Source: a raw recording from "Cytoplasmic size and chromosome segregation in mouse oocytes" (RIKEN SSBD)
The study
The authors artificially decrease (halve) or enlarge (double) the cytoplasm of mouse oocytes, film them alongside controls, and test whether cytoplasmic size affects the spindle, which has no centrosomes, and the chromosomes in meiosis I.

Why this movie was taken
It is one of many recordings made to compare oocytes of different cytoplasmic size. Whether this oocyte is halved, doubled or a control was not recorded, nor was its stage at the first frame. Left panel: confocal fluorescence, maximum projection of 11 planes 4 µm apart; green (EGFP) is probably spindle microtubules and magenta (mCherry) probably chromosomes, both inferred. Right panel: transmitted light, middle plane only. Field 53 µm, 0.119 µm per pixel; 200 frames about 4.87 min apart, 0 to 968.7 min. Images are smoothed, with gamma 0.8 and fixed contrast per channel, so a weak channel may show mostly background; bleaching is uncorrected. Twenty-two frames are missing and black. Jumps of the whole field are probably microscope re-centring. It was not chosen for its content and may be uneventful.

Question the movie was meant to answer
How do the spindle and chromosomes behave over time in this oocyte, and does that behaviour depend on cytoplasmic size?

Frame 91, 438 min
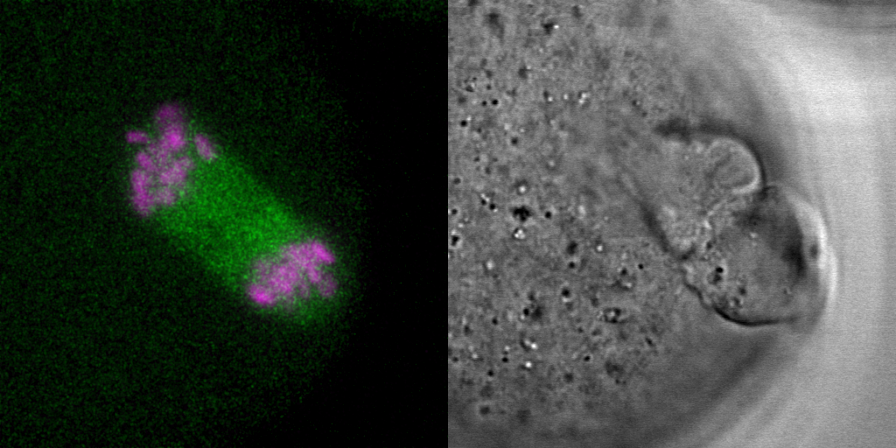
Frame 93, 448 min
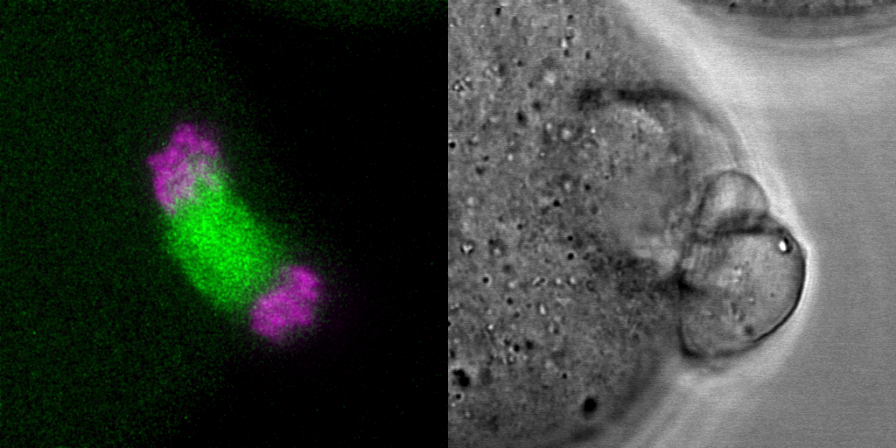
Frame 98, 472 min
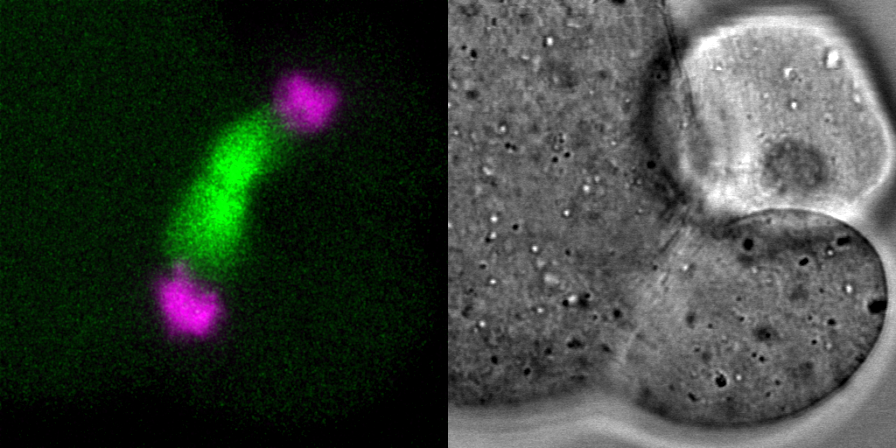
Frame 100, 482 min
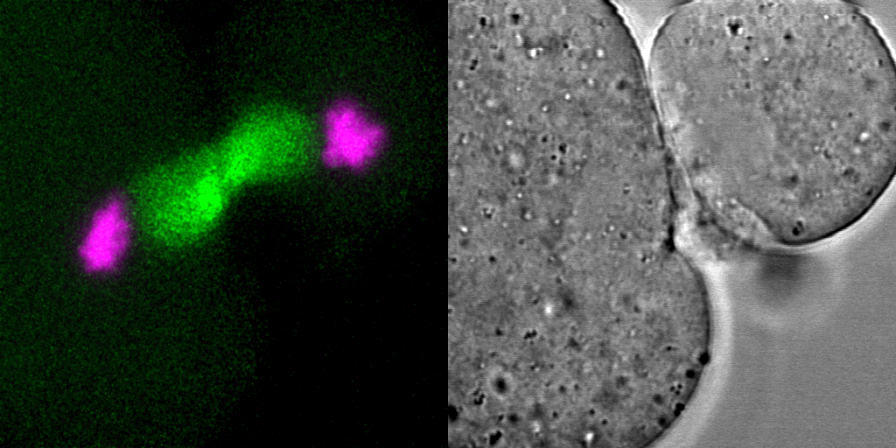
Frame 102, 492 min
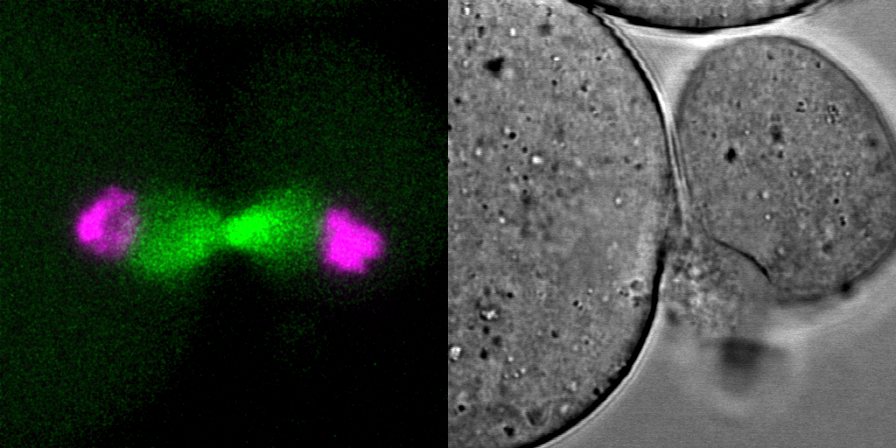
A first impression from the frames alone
The oocyte switches which lobe, and apparently which chromosome set, becomes the polar body after anaphase. At 448 min one homologue set lies inside the oocyte and the other beneath the first cortical lobe. By 467-472 min the spindle has turned across the bases of two large lobes. By 482 min the formerly inner set occupies the second lobe, which becomes the polar body, while the first lobe is reabsorbed by 487 min. This suggests that polar-body fate was still open about 40-50 min after homologues separated, and that both sets could activate cortex when the spindle was not anchored. The lobes and the turn are seen. Set identity rests on continuity across 5-min frames, and the cause is inference. If real, it bears on ideas that the outer or inner set is fixed by spindle position before anaphase.

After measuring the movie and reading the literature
Egg swaps which chromosome set it ejects
In one mouse egg cell filmed during its first division, two bulges formed near the two separated chromosome sets, and the spindle then turned so that the set lying further inside the flattened image was ejected while the set nearer the edge was taken back.

The decisive test, the 3D depth of each chromosome set, cannot be run: this copy holds only a maximum projection. The reversal is one event, in 1 of 4 movies.

A mouse oocyte discards half its homologous chromosomes into a polar body. In meiosis I the spindle usually stands end-on to the surface, so the outer set leaves. Here the set that looked outer stayed.

The sets separate at about 433 min. By 438 min two lobes are visible: a granular one overlapping the lower-right set, B, and a clear one beside the upper-left set, A. B remains with its lobe until about 467 min. A then enters the clear lobe, which becomes the polar body; B returns to the oocyte and its lobe is resorbed by about 487 min. The pair axis turns from 139 to 22 degrees between frames 91 and 100, never more than 22 degrees per frame, with the sets at least 18 µm apart. A swap of identity is very unlikely, and frames are not repeated.

Projection could have produced the 'inner' label. B was 13.4 µm and A 20.8 µm from the projected edge at frame 90, and the order reverses by 458 min. But the transmitted-light edge is blurred before anaphase and sharp after, so the chromosomes lay off the equator and both sets may have been near the cortex; green-edge width did not confirm this. Projection could not easily produce the return of B or the lost lobe. Some whole-cell roll is likely and was not subtracted.

I favour a subcortical, oblique or near-parallel anaphase I spindle with a lobe at each set and a choice by symmetry breaking. Two of three other movies show two lobes and a turn, but neither reverses: their sets start about equal, and the set that becomes nearer the edge is ejected. The fourth is not testable. The oocyte may be halved (radius about 30.5 µm), but treatment is unlabelled and the cause untested.

The nearest known work is in meiosis II: twin protrusions, rotation, collapse of the losing lobe, the nearer set ejected in 76.4% of cases (PMC8448345). Non-perpendicular meiosis I spindles are also reported (PMC6168559). What remains new is one meiosis I example where the set nearer the projected edge is retained. The source abstract does not mention it; the paper itself was unavailable. It bears modestly on meiotic-drive work, which treats the cortical set as destined for the polar body (PMC6063951). The raw z-stack would settle it.

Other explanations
1. True reversal from a clearly inner/outer start: A deep, B already in its lobe, then a switch. About 17%. For: projected distances 20.8 vs 13.4 and 15.7 vs 5.5 µm. Against: the clear lobe is beside A by 438 min; the plane is off-equator, so A's depth is probably overestimated.
2. Identity swap by crossing or end-over-end turning in z. About 3%. For: only a maximum projection. Against: steps of 22 degrees or less, separation at least 18 µm after frame 90.
3. Rolling of the whole oocyte as the main cause. About 5%; some roll is likely, since the focal plane moved relative to the equator, and its share of the turn was not measured. Against: the cell body stays on the left while B moves from lobe to oocyte, A from oocyte to polar body, and a lobe is resorbed.
4. Splice, repeat or saturation: excluded.
5. Surgery or small cell size loosening spindle anchoring: a possible contributor, not testable because treatment is unlabelled.

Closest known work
Nearest: PMC8448345 (opened passages; Dehapiot 2021), meiosis II in activated mouse oocytes. Same: two protrusions over the two sets, invagination between them, rotation, collapse of the protrusion over the internalised set, stochastic choice; the ejected cluster tended to be nearer the cortex beforehand in 76.4% of cases, so the farther one was ejected in about a quarter. Differs: meiosis II, spindle parallel from the start. Left as new: one meiosis I example in which the set nearer the projected edge is retained.
PMC6168559 (opened passages; Wei 2018): meiosis I; untreated non-perpendicular cortical spindles exist, furrow early at the near cortex, and 13 recovered asymmetry when one pole anchored. It cites earlier claims of a parallel meiosis I spindle rotating 90 degrees after anaphase. Differs: no twin lobes in meiosis I and no reversal in the passages read; its movies were not seen.
PMC3179692 (opened passages): cap protrusion and one-sided midzone furrow rotate the meiosis II spindle.
PMC6063951 (opened passages): treats a cortically positioned homologue set as destined for the polar body.

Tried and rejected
K-means tracking of L24 fails at frames 115-117, 119, 120 and 122 because one set dims; those angles are discarded. Circle fits fail where lobes dominate (frames 86, 91, 97-101, 104 and others) and were not used. Green-edge width did not separate focal positions, against my off-equator reading; the transmitted-light edge did. Whole-frame gradient rises in the same frames but is less specific. An early idea of a full-size oocyte seen only as a cap was rejected: radius is about 30 µm before and after focus reached the equator. Set A is dimmer than B in frames 95-97 (98-109 vs 136-143); this may mean different depths but does not say which was nearer the cortex.

